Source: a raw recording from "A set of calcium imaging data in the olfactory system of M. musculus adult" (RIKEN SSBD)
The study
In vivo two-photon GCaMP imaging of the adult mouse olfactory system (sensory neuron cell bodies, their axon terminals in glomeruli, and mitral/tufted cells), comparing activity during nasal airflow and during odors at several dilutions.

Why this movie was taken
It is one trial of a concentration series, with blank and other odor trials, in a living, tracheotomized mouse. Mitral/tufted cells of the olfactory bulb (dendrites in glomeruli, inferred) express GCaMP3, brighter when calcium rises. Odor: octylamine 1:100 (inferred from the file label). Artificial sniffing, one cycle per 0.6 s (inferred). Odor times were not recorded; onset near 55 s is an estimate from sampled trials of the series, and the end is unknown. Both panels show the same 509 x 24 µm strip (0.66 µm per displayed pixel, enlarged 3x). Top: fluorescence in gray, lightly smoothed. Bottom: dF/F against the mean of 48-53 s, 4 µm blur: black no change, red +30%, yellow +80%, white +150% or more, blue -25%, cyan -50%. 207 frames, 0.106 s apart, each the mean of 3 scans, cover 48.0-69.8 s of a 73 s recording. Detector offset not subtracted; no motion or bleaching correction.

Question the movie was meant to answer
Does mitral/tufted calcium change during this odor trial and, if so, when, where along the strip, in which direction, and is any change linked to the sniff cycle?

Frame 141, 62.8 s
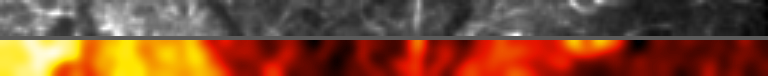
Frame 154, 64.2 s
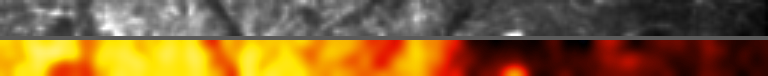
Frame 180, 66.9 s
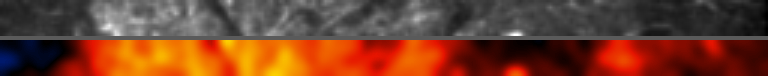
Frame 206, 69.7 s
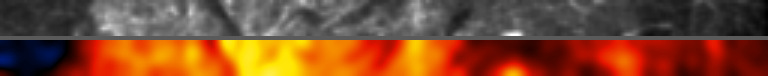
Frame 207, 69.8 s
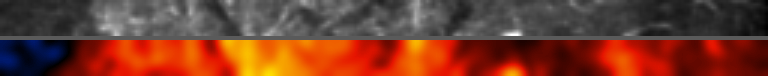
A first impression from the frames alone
Sniff-paced pulses return about a quarter to 0.4 of a cycle later than before odor, by different amounts in neighbouring glomeruli. Frames and earlier measurements: after about 63 s pulses keep a period near 0.6 s but peak about 0.25 s later in the cycle at 150-300 µm and about 0.17 s later in the first glomerulus. The lead also reverses: 150-300 µm led slightly during its strongest response and lags by about 0.1 s at 62.9-64.2 s. The right end and the blank trial keep the old phase, which argues against a clock slip of the whole recording. Inference: odor-driven and airflow-driven inputs may reach the same tufts at different phases, with odor input winning after the transition, or inhibition may delay each pulse. Phase coding of odor identity is known. A phase shift that outlasts the strongest response, and perhaps the odor, would be a timing after-effect.

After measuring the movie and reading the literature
Sniff-paced pulses run late after a strong odor
In one mouse's smell center, sniff-paced pulses in two neighboring units came about a third and almost half a sniff late after the strongest response to an odor, and stayed late until the recording excerpt ended about seven seconds later.

First, what could not be tested: there is no sniff, valve or odor-concentration record, no sensory-axon recording and no repeat trial. The cause, and even the moment odor ended, are inferred.

What is seen is firm. Before odor the glomeruli pulse once per artificial sniff, nearly in step. With octylamine 1:100 the unit at 145-300 µm rises about fourfold yet pulses at its old phase, while its neighbour at 60-145 µm runs about 60 ms late. Near 62.3 s the large response collapses. Pulses return about 270 ms late at 145-300 µm and 200 ms late in the neighbour, and stay so to the end of the excerpt. Their order reverses. Troughs and rises move with peaks, so a longer calcium decay is not enough. Planted shifts are recovered within about 5 ms, but the blank drifts by up to 26 ms, which sets the floor. Averaging three scans delays all epochs alike and cannot make the shift.

Across three units and three octylamine doses, a late lag stands clear in 7 of 9 cases and falls with dose at 145-300 µm: 271, 223 and 99 ms. A further delay after the strong response appears in 5 of 9. The unit at 0-45 µm shows none (0 of 3), and at 1:8100 the 60-145 µm unit never shifts. Both main units return to their old phase in 2 of 2 non-octylamine trials, though the 0-45 µm unit lags late with Pna.

The first reader's control at the right end fails: no rhythm is measurable there in this movie. A pump slip remains unlikely because neighbours move by different amounts, within single trials. At 0.45 cycle, later and earlier are almost interchangeable; lower doses favour later.

Steps about 6 s apart suggest odor flow stopped just before the shift in the two higher doses. The best account is lasting octylamine drive that arrives later than airflow drive. Residual amine is its simplest source, and incomplete clearance is reported in a similar preparation. Fading concentration alone does not fit at 145-300 µm but is not excluded in the other two units. Inhibition is a live rival: Pna delayed 145-300 µm by 83 ms during odor without any rise in level, and one shared odor phase fits poorly.

Odor-evoked phase shift is known (PMC7378796) and is evidently the topic of the likely source paper, which I could not read. Left as new, in open papers searched, is a delay that grows after the strong response and with dose. I call it a real effect in one mouse and a new case of a known kind.

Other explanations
1. Residual amine in nose or tubing as source of the lasting drive (about 50%, overlaps the best explanation). For: dose-graded; a published artificial-inhalation study reports incomplete clearance. Simple fading to a lower concentration does not reproduce the late component phase in 160-295 um (+277, +242, +213 late against +3, +133, +170 ms during odor), though intervals at 1:8100 meet (177-246 against 144-190). It is not excluded in 65-135 um (during odor at 1:8100 +297 [244,349], a weak component; late +249, +231) or 0-45 um (during +152 to +201, late +211 to +229, overlapping). So the argument against it holds in 1 of 3 units. Untested: odor concentration.
2. Sniff-locked inhibition, or release from block by strong drive (about 30%). For: near antiphase at 1:100; level falls to about 1.5x near 63 s before pulses return; Pna phase shift without excitation. Against: graded, not antiphase, at 1:8100. Untested: no inhibition measured.
3. Pump clock slip (about 3%). For: no verified unshifted region in main. Against: relative timing of neighbours swings from -78 to +96 ms; in 1:300 one peak goes +146 to +231 while the neighbour goes +114 to +76; in 1:8100 160-295 um lags +99 and 65-135 um +10.
4. Calcium kinetics or waveform alone (about 5%). Decay change adds about 18-30 ms; slower rise plus decay 69 ms; longer drive from fixed onset up to 199 ms; measured troughs move 202-277 ms. Ordinary kinetics differing between low and high calcium may still distort lags.
5. Period error, slow trend: rejected by blank and planted shifts.

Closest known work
Nearest opened: PMC7378796 - sniff-locking of sensory, mitral and tufted cells, with odor-evoked phase shift in putative mitral cells, described as phase advance. Same: odor changes sniff phase. Left as new in the open papers searched: a delay that appears or grows after the strong response, differs between neighbouring glomeruli and grows with dose.
PMC13066794 (opened): glomerular activity after odor persists and is inverted, awake mouse; no sniff-phase analysis in passages searched.
PMC6597857 (opened): artificial inhalation, diverse latencies, post-stimulus transients put down to incomplete clearance; no lasting phase shift in passages read.
PMC8059884 (opened): glomerulus-specific glutamate latencies, some slow returns after offset; cites odor afterimage and persistent discharge work.
PMC6306510 (opened): higher concentration shortens latency, during odor.
PMC3578271 (opened): OFF responses in juxtaglomerular cells.
PMC12236928, PMC3610170, PMC3027679 (opened, word searches only): no match seen.
Not opened: Iwata et al. 2017 (no PMC copy found), probably the closest of all; PMC3761593 (Patterson 2013; tried, not available).

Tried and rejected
P = 0.6 s drifts about -35 ms by the end of the blank; replaced by 0.5985 s. Right end as clock reference: pooled and bootstrapped, still too weak in main. Single common odor phase: poor fit. First planted-shift test faulty (shift in both epochs), redone in a check. Fixed linear deconvolution leaves lag unchanged by construction, so not independent evidence. Claim that dilution is excluded for all units: narrowed to 160-295 um after a check. Motion, repeated frames, saturation: rejected.
PROCESSING: averaging three scans limits timing detail to 0.106 s per frame, but delays every epoch and region equally, so it cannot create a lag between epochs; blank and planted shifts agree. Smoothing is spatial; the gray panel, not the colour map, was measured. Narrow 24 um strip: depth of focus and neuropil mixing between units remain possible; x position shifted by about 0.25 px late, too small for a phase change. The excerpt stops at 69.8 s, so recovery was not seen.

